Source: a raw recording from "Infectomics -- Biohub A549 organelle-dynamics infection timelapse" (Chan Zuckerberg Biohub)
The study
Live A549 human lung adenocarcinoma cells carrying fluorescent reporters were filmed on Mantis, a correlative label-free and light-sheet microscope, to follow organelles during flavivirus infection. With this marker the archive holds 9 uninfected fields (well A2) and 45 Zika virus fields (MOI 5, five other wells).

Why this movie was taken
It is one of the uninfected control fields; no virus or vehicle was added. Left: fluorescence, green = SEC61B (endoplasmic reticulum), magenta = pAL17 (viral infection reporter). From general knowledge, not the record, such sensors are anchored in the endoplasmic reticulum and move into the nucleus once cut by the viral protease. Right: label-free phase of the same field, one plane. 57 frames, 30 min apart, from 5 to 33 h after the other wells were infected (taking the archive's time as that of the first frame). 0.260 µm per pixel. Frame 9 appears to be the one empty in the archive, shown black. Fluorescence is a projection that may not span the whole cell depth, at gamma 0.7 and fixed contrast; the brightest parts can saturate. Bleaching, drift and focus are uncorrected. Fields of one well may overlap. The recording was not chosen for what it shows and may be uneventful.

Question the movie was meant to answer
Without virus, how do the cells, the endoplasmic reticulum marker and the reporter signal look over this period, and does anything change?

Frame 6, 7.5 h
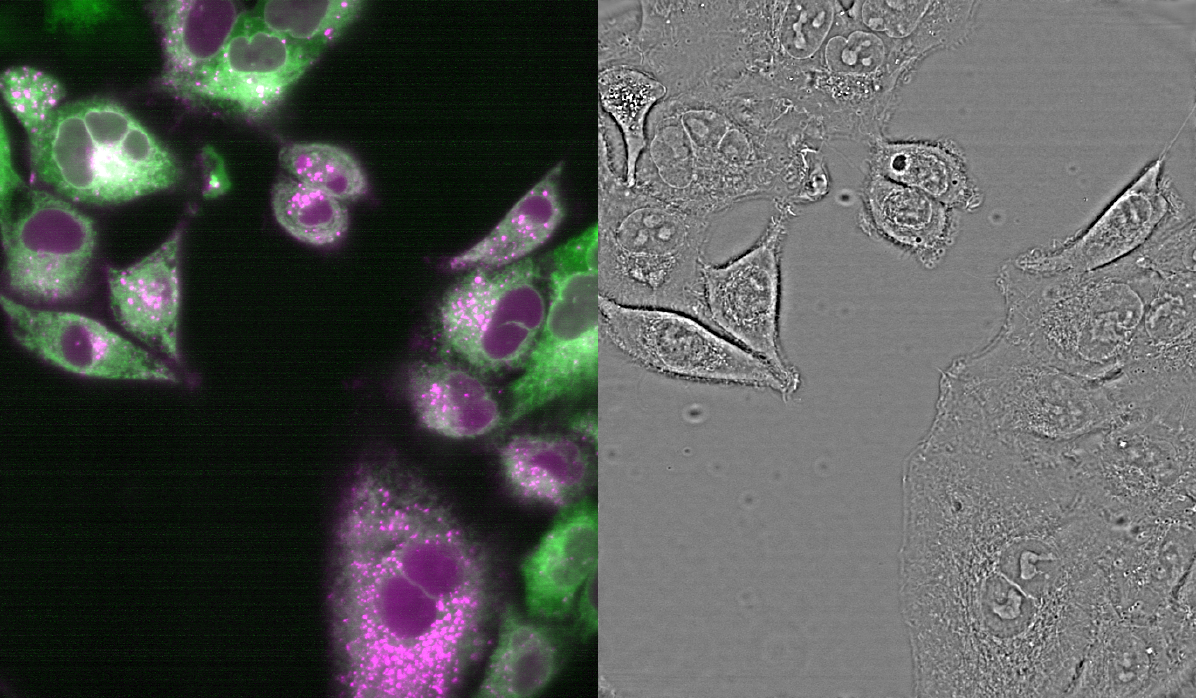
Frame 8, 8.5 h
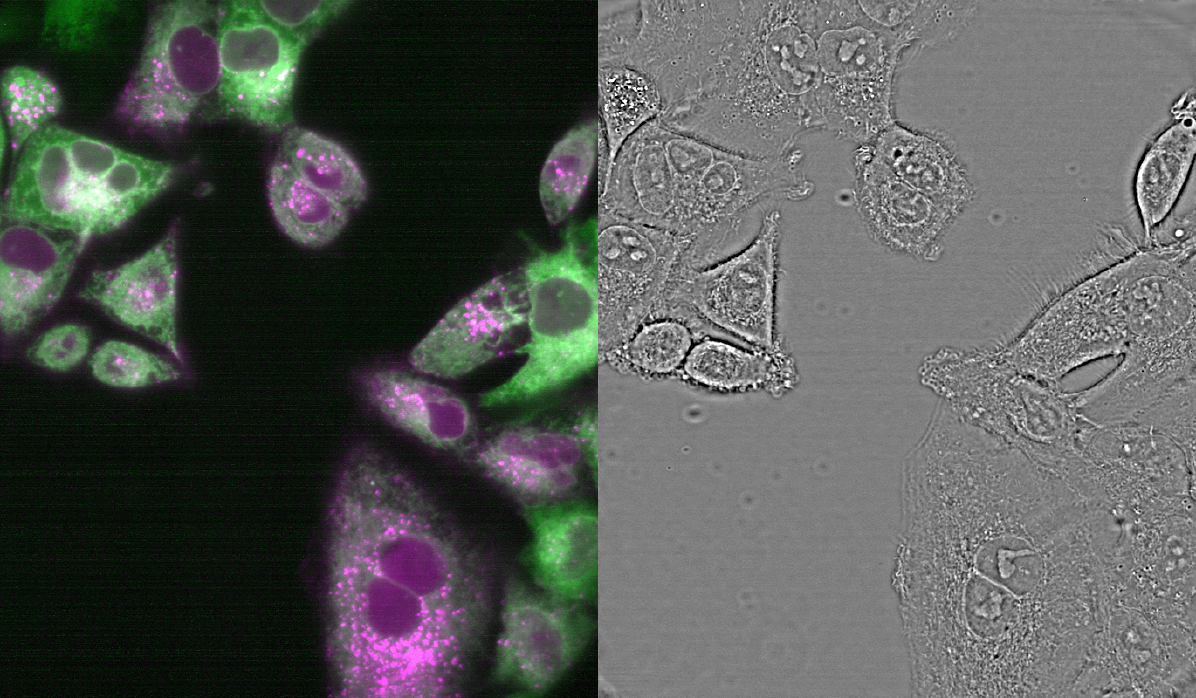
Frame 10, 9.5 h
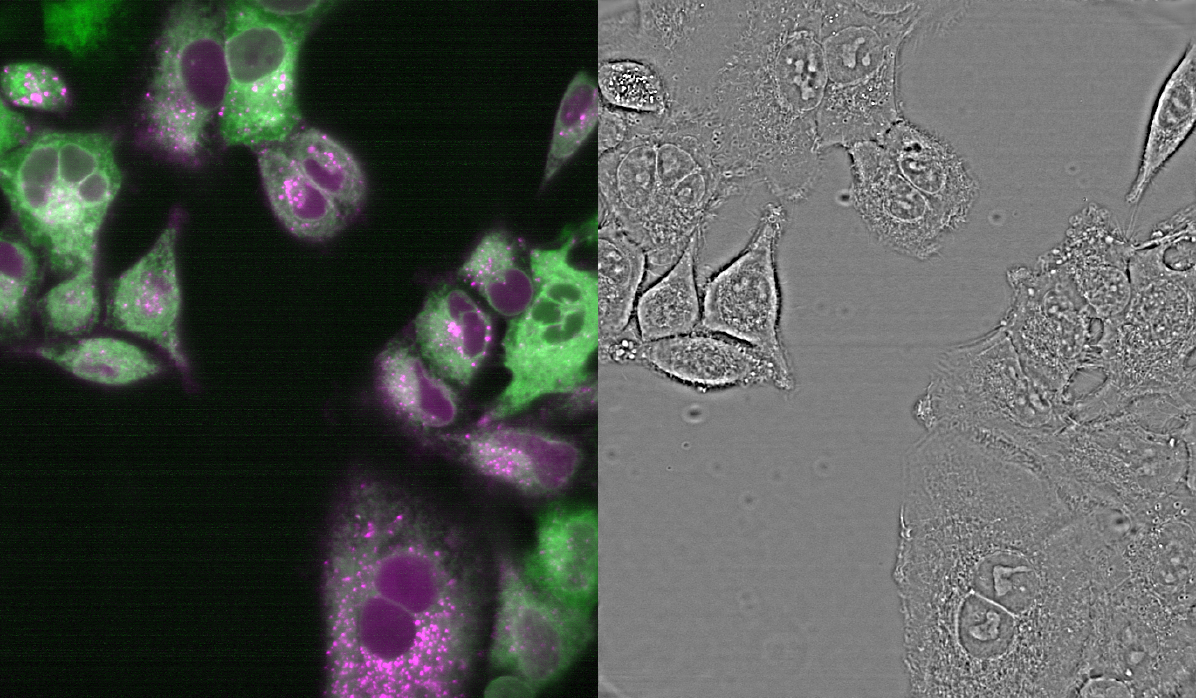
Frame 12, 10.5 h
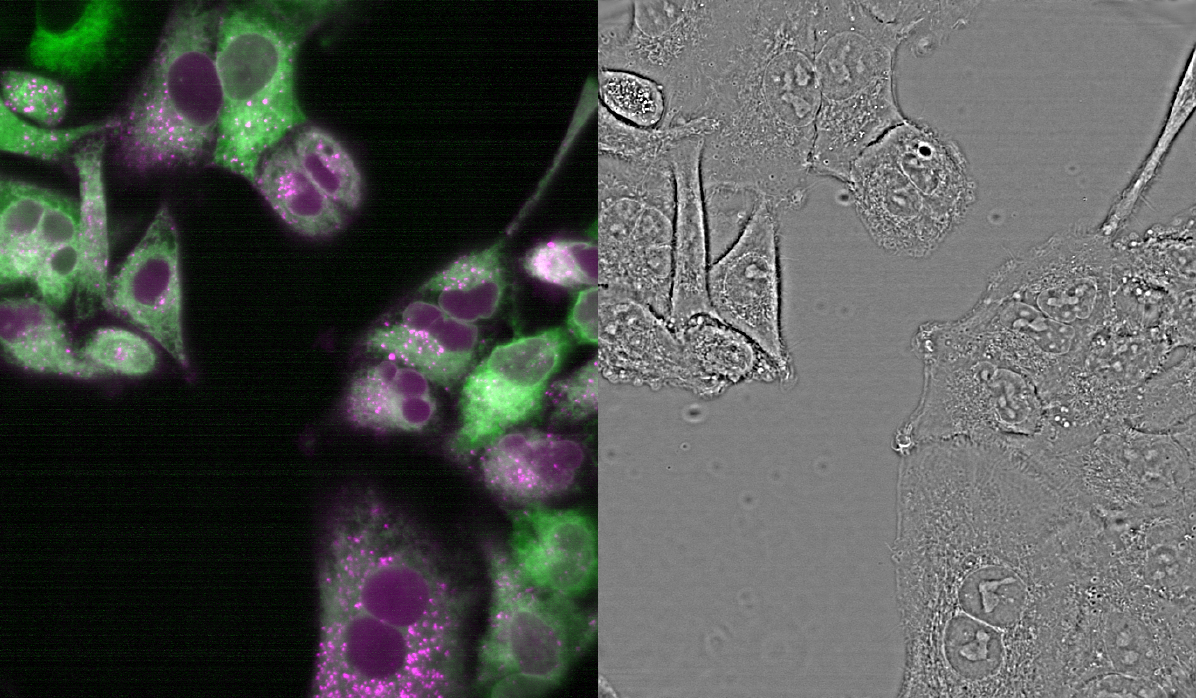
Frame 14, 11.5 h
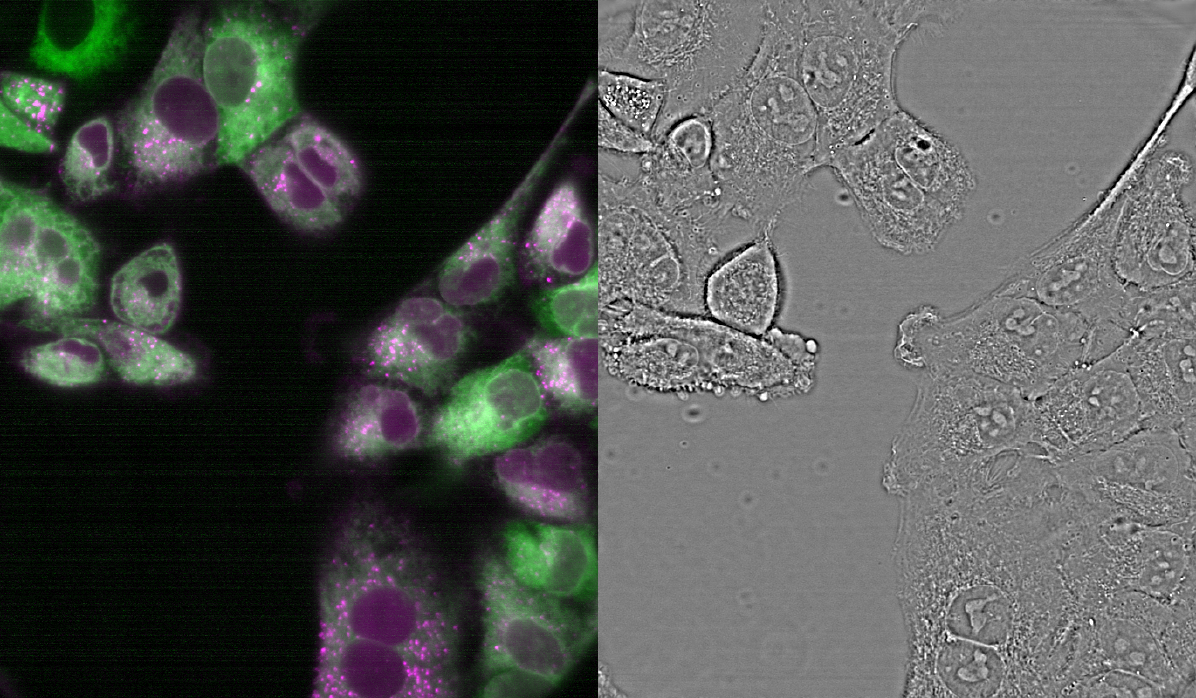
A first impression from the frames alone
The vacuolated pair may be one binucleate cell that stopped cycling after failed cytokinesis. Frames: two round bodies are distinct at 7.0 h. From about 8.5 h the two nuclei share one rounded outline in phase and move as a unit, with nuclei side by side, to 33.0 h. Other sister pairs in the open usually separate or change neighbours. The pair shows no further mitosis for 26 h, while a cell born at 6.0 h divides at about 28 h and another, probably born at about 10 h, divides at about 28 h. A dark seam between the nuclei in some frames (about 16 to 22 h) supports two cells, so this is open. Known: A549 cells have wild-type p53, and tetraploid cells from failed cytokinesis often arrest in G1. Inference: the large vacuole or an incomplete abscission could have led to re-fusion and arrest. The notes treat them as two cells and only guess at a cell-cycle delay.

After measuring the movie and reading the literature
Side-by-side sisters look like two separate cells
Two lung cancer cells from one division stay pressed together for 26 hours and look like one cell with two nuclei in the label-free image, but from 17 hours on a gap in their internal membranes fits two separate cells, which had simply not divided again by the end.

A cell with large vacuoles sits alone between two islands of A549 cells. It rounds at 6.5 h and is two bodies with a clean cleft at 7.0 h. From about 8.5 h the daughters lie under one outline in phase, nuclei pressed together, and neither divides in 26 h. The first reader asked whether they had fused back into one arrested binucleate cell. The outline and missing mitosis are right; the fusion reading is not supported.

No membrane dye or depth stack is available, so membrane continuity was not tested directly. The endoplasmic reticulum marker is the best substitute. A strip poor in SEC61B runs from between the nuclei to the cell edge, on one side early and on both sides from about frame 25. A test applied by one rule found both sides below half the local ER level in 13 of 14 frames from 17 h, and 14 of 14 in overlapping field fov1, against 0 of 10 readings of a true binucleate cell in the same field. fov1 is a second view of the same pair, not a replicate.

Several results went the other way. At 9.5-15.5 h one side was open in 6 of 7 frames, so shared cytoplasm then cannot be excluded. Two other same-rule tests failed to separate the pair from the control, so the successful one was a third attempt. An apparent drift in colour between the halves did not hold up over whole halves and is withdrawn. Hand-placed lines gave a median of 0.32 against a worst control of 0.61, but were chosen by eye.

Could the projection have produced this? It can hide a tilted boundary between rounded, overlapping cells, which may explain the early open side; it could also make thin regions look like a seam, though a persistent strip meeting the nuclear contact from both edges fits a boundary better. Drift and repeated frames are unlikely, given the second view.

Phase misleads: in one event in fov1, two cells apart at 24.5 h look binucleate at 26.5-29.5 h and then slide apart.

The missing mitosis concerns one pair, cut off by the end of filming; the four cycles traced last about 18 to more than 22 h. Arrest and any vacuole role are untested. About a fifth of untreated A549 cells lower CDK2 activity after mitosis through p21 (PMC11876327), and failed cytokinesis alone need not arrest cells (PMC554097). The record is silent. This is most likely an ordinary pair of sisters that stayed together.

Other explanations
1. One binucleate, arrested cell throughout (the first reader's reading): about 5%. For: one outline, apposed nuclei, no mitosis, open ER on one side at 9.5-15.5 h in 6 of 7 frames. Against: two-sided seam in 13 of 14 later frames, unlike the giant cell (0 of 10).
2. Temporary joining or a wide bridge until about 16 h, then separation: about 5%. For: the same early open side. Against: distinct cleft at 7.0-7.5 h; projection overlap explains it as well. Untested.
3. Two sisters with a lasting thin bridge: about 2%. Nothing demands it; no midbody marker.
4. For the missing mitosis in two-cell readings: slow cycling, or spontaneous p21-type quiescence, known in A549. Not separable here.
5. Vacuole-caused failure or arrest: untested, one case. Vacuole-like bodies are present in both halves at frames 22-28, so no transfer is implied.
6. Artefact of drift or repeated frames: unlikely, as fov1 shows the same.

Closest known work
Nearest opened: PMC11876327 (passages): p53 wild-type lung cancer lines including A549; about 21% of A549 cells lower CDK2 activity on leaving mitosis, p21-dependent (Fig. 2g). Same: untreated A549 daughters may not promptly re-enter the cycle. Differs: reporters and many cells; here one pair without a reporter. Nothing is left as new.
PMC554097 (passages): after cytokinesis failure in human fibroblasts, G1 arrest follows damaging drug treatments but not failure alone. Differs: here cytokinesis did not visibly fail.
PMC4224386 (abstract only): p53 and G1 arrest of tetraploid cancer cells; tetraploidy not shown here.
PMC5287111 (abstract only): failed cytokinesis activates p53 through extra centrosomes; same objection.

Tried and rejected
Ring intensities and nuclear segmentation failed where nuclei merged with the seam; only clean outlines used. Two bottleneck path tests failed from misplaced end points, merged masks and an occupied background patch; not used. Same-rule angular sweep and radial ratio did not separate pair from control; the former because nuclei enter the line, the latter probably because masks swallow the seam. The outward-path test was the third same-rule attempt and the only one that separated them, so it carries a multiple-tries risk. Colour divergence (one disc per half, frames 12-20 unusable) did not survive whole-half measurement. The first reader's '6.0 h to about 28 h' cycle was not confirmed: the elongated cell dividing at about 28 h traces to the 8.5-9.5 h division.

